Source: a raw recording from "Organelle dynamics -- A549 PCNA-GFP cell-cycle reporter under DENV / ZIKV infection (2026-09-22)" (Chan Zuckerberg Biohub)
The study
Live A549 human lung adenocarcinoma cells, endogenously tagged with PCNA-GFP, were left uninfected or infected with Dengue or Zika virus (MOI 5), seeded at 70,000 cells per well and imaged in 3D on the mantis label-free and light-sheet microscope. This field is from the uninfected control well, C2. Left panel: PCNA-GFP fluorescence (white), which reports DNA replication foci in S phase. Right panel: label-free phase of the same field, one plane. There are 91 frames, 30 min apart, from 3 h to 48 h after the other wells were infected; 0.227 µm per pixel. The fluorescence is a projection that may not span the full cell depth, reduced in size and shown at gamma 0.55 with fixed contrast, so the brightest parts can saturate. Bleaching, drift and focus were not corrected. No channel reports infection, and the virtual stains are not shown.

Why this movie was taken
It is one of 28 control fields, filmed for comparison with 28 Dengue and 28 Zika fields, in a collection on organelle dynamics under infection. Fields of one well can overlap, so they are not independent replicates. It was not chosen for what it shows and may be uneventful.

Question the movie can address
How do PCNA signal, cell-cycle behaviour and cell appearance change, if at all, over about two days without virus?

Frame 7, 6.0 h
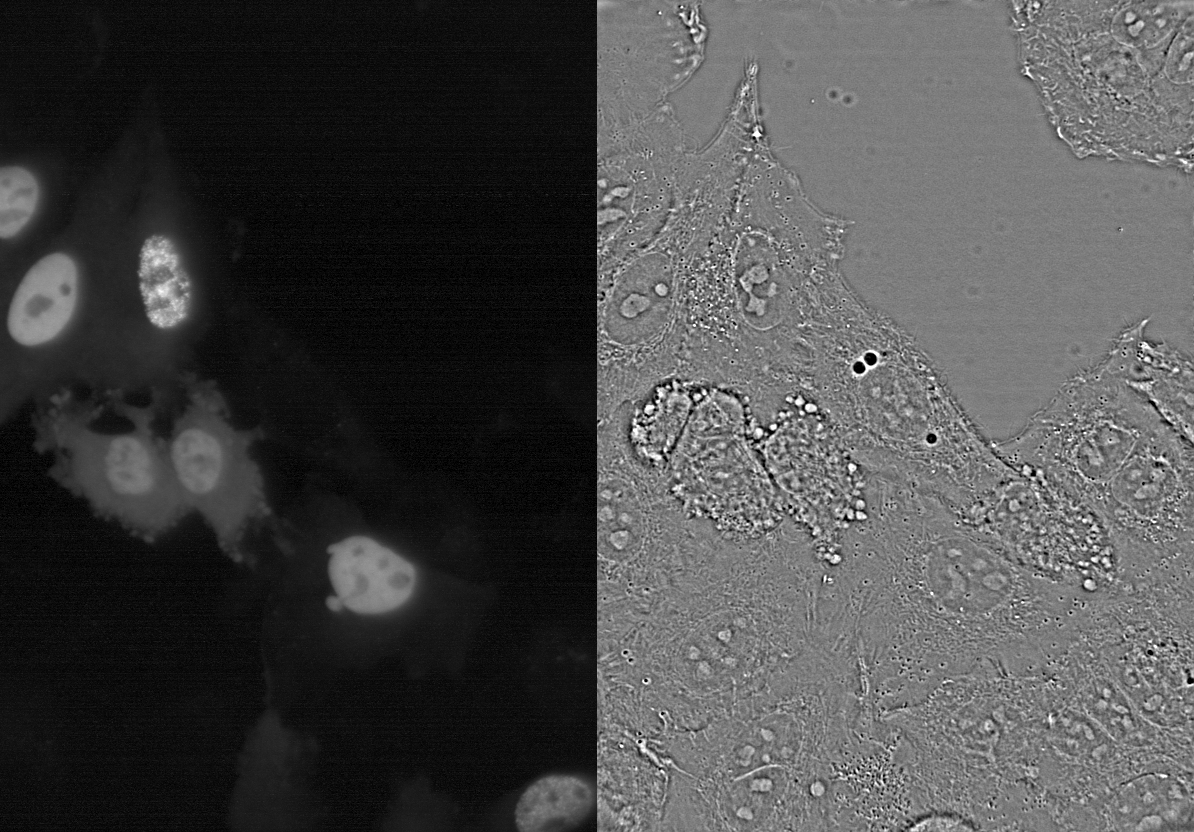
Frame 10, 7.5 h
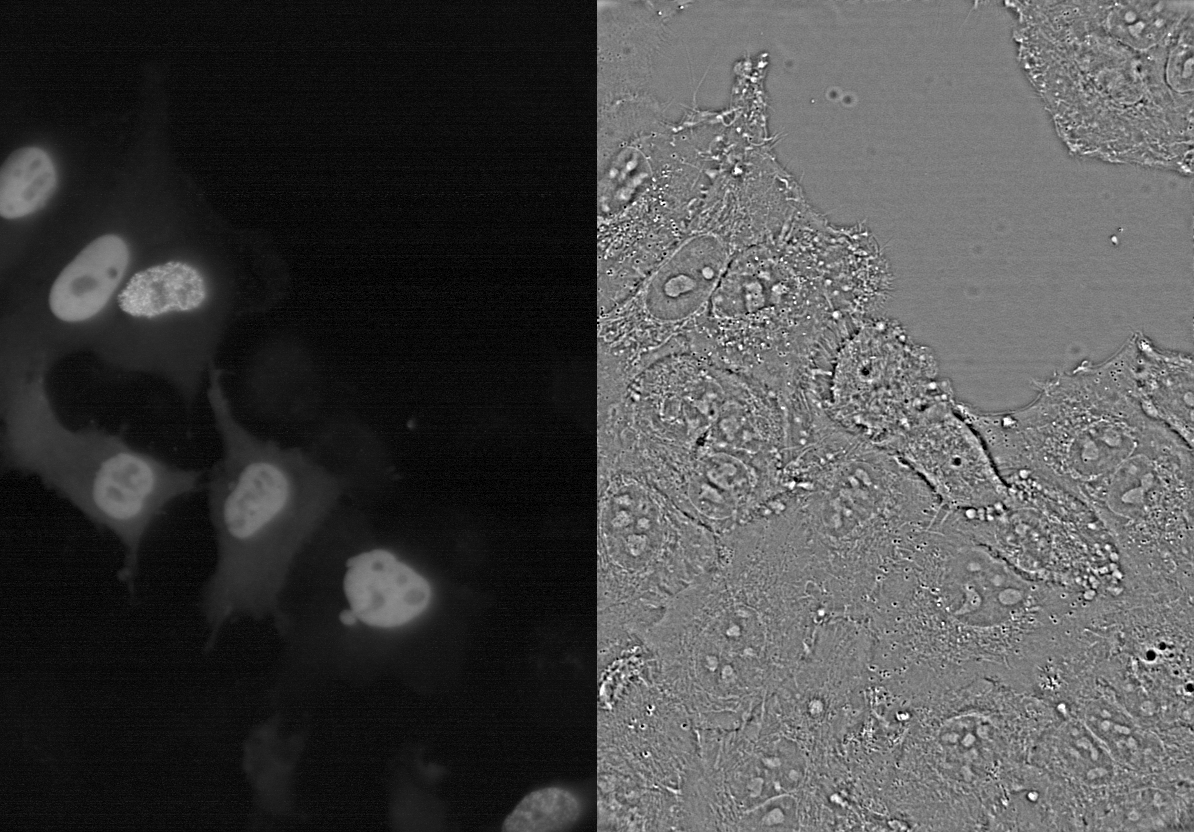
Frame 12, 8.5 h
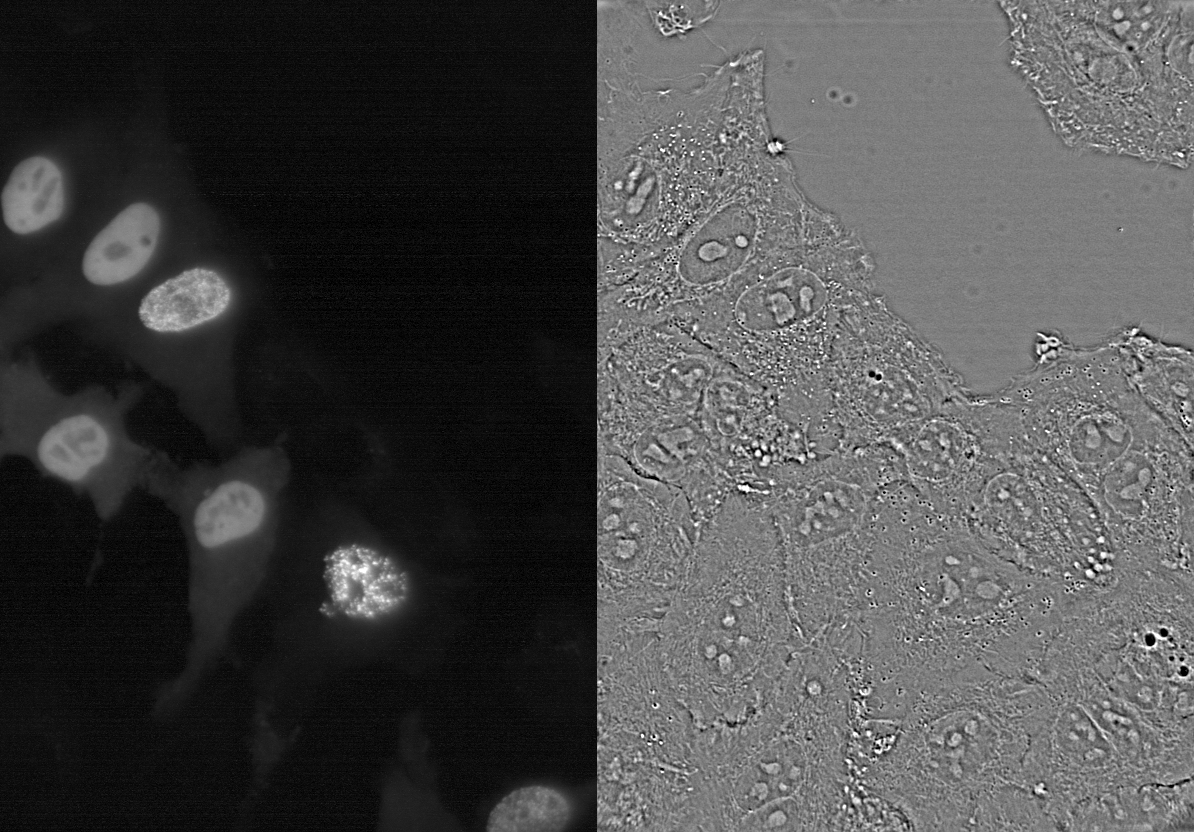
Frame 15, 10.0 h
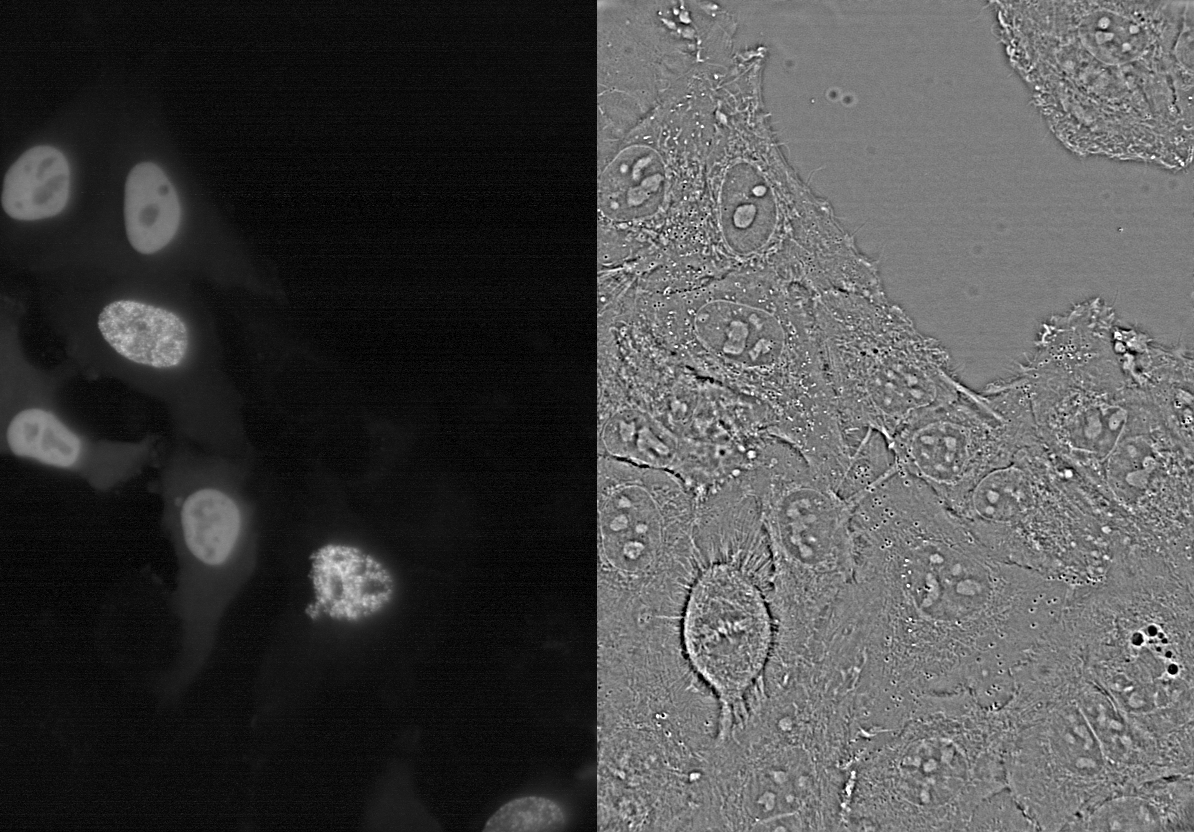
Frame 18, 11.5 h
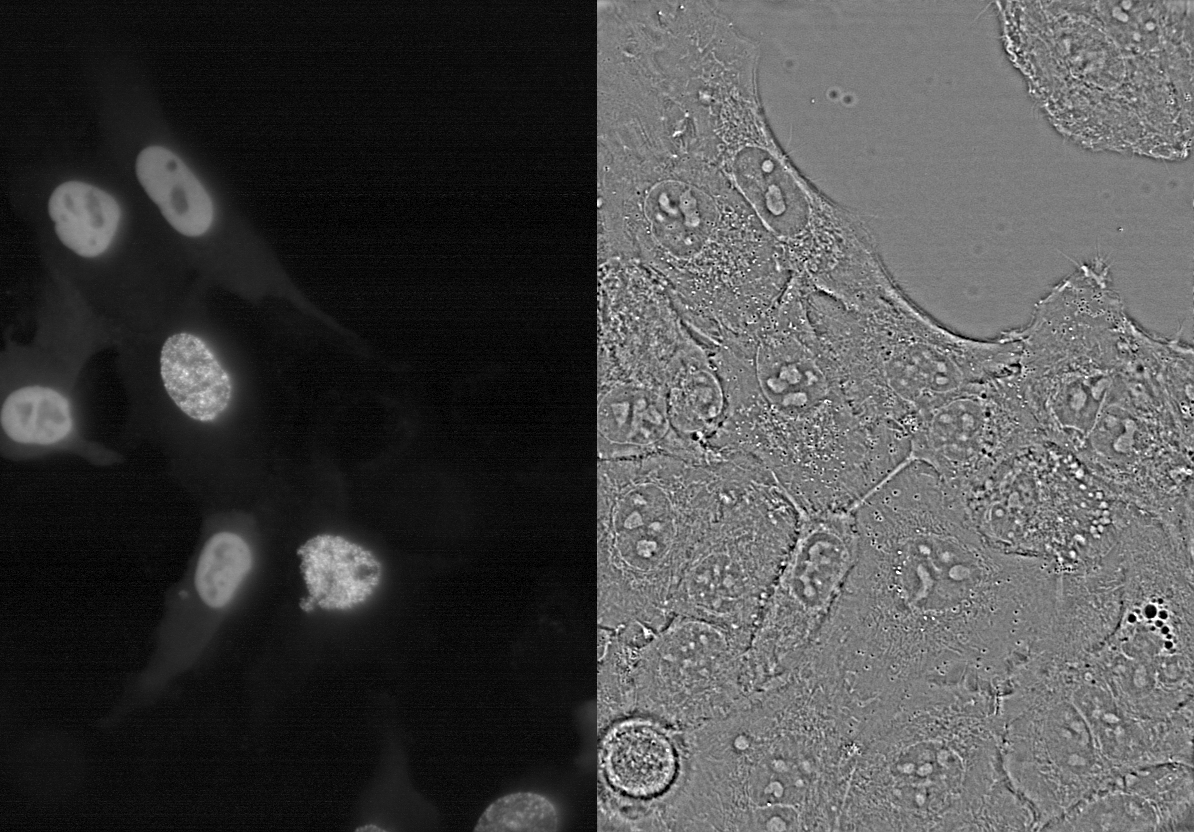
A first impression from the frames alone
S phase opens with abrupt coarse PCNA foci and a depleted nucleoplasm, then becomes finer and more even. Seen: three nuclei go from smooth to packed with bright coarse foci within about 30 to 60 min. Nucleoplasmic signal dims at the same time. Over the next hours the foci become finer and denser, and only much later rim-lined and clustered. The lower-edge nucleus, clumpy at 3.0 h and finer by 5.5 h, may be a further case. The lobed parent and its daughter both do this. Established: early S is usually described as many small foci, with coarse patterns late. Inference: clustered origins may fire together and draw on a limited PCNA pool, or PCNA may be retained at stressed forks or repair sites at S entry. Nuclear thickness and projection could exaggerate coarseness, but three nuclei in different places show the same order.

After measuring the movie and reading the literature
DNA copying starts with contrasty spots, then evens out
When these lung cancer cells begin copying their DNA, the PCNA marker changes from smooth to sharply speckled within about half an hour to an hour, and in all 27 nuclei that could be compared it was more even about four hours later; the spots lost contrast without measurably shrinking, and a published study of HeLa cells describes much the same course.

The first reader saw three nuclei turn from smooth to coarsely speckled and then finer, against textbook early S. The course is real: in the lobed nucleus focus contrast rises about fivefold between frames 11 and 12 and halves in 3.5 h; its daughter does likewise from frame 81, and the upper nucleus, entering at frame 4, evens out more slowly.

It repeats. In 28 S entries from six movies median contrast goes from 0.038 to 0.176, and is 0.126 at about 4 h, lower than at onset in 27 of 27 comparable nuclei. A Sobel measure agrees in 26 of 27, and the display gamma makes no difference. Later recovery is less uniform: 22 of 24 by contrast, 18 of 24 by Sobel, 14 of 24 by pixel variation. Smooth neighbours stay smooth (63 comparisons), so a lamp or focus step is excluded. My search favoured sudden changes; a looser one added two fast entries and no slow one.

'Coarse' is not supported as focus size: apparent width is 0.76 um at onset and 0.75 um at 4 h. Autocorrelation length, however, is slightly higher in the first hours in the lobed nucleus and its daughter, and blur limits what this projection can show. Onset is not wholly sudden: faint foci are up one frame earlier in 17 of 28. Dimming is weak: the darkest tenth falls 7-11%, in 18-19 of 28, while the 20th percentile is unchanged and the median local floor rises.

The projection matters. Mean signal jumps 26% at onset, as a maximum projection of unchanged PCNA would give; doubling crowded foci of fixed width then lowers contrast by about the observed amount. Contrast therefore cannot count foci, and brightness cannot measure PCNA. From onset to 4 h nuclear area grows 20% in 27 of 27 with nearly flat mean signal.

Inference: normal S entry, with many early sites loading PCNA at once and then crowding in a growing nucleus. Stalled forks and a limiting pool are unsupported, not excluded; neither can be tested here without EdU, RPA, damage markers or 3D data.

The record has no paper. PMC11311332 already reports, in HeLa, a steep rise from many small foci at S onset, a plateau or decrease for about 2 h, then a rise. A549, a longer dip and unchanged apparent width are the modest additions, all controls coming from one well.

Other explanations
1. Projection or crowding makes the look of 'coarse then fine' (likely contributes; about 10% as the whole cause). For: mean jumps x1.26 at onset in 28 of 28, and a maximum projection of unchanged PCNA gives x1.20-1.45 in simulation while a mean projection gives x1.0. So brightness and dimming cannot be read as amounts. Against: onset is absent in 63 neighbour comparisons.
2. Replication stress or repair, PCNA held at stalled sites (about 3%). Seen in every entry found, S goes on; but no marker, so untested.
3. A limiting PCNA pool drained by an origin burst (about 5%). For: p5 and p10 fall 7-11%. Against: not in 9-10 of 28, p20 unchanged, floor rises; glare hides true depletion, and simulation shows 9-15% p5 loss with half of all PCNA bound.
4. Virus effect (<1%): in 22 control entries.

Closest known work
NEAREST: PMC11311332 (opened). HeLa Kyoto, endogenously regulated PCNA-mCherry, live. Sobel-adjusted signal rises steeply at S onset 'attributed to the rapid formation of a large number of small replication foci', then 'a plateau or decrease lasting approximately 2 h', then a rise. Same: fast rise, early dip, later rise. Differs: cell and tag, trough at 3-4.5 h here; the passages read give no focus width or nucleoplasm measure. Figures not seen; text cites Figures 1F and S1 for the curve. Left as new: A549, a longer dip, unchanged apparent width.
PMC3447815 (opened): HeLa chromobody; small diffuse foci early, number and volume rising; no early contrast peak in passages read.
PMC4829660 (opened): moderately more foci in mid than early S in human confocal data; same direction as our small density rise.
PMC4725372 (opened): bound/free ratio constant through S; fast fraction 31% in replicating, 82% in non-replicating cells. Fits loss of free pool at entry, not a special early shortage.
PMC5464964 (opened): RPE-1; intensity spread grows to the end of S, no early peak described; differs from ours.
PMC11765805 (opened): no relevant passage found.

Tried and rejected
Threshold relative to nuclear peak shrank the mask on speckled nuclei; replaced. A check printed nothing; rerun as a check. Upper-nucleus track merges with a neighbour at frame 10 in a check, not used after frame 9. My first report said nuclear PCNA rises to 4 h; dropped, because mean signal is flat (x0.96-0.98) and the summed rise is nuclear area (x1.20). Median local floor alone rejected for nucleoplasm because overlapping foci lift it, but reported. Overlap test failed in a check on a format error, redone with a positive control (210.6 for overlapping halves, 25-46 for fields). Searches 27, 28, 32, 33, 35 gave nothing closer.

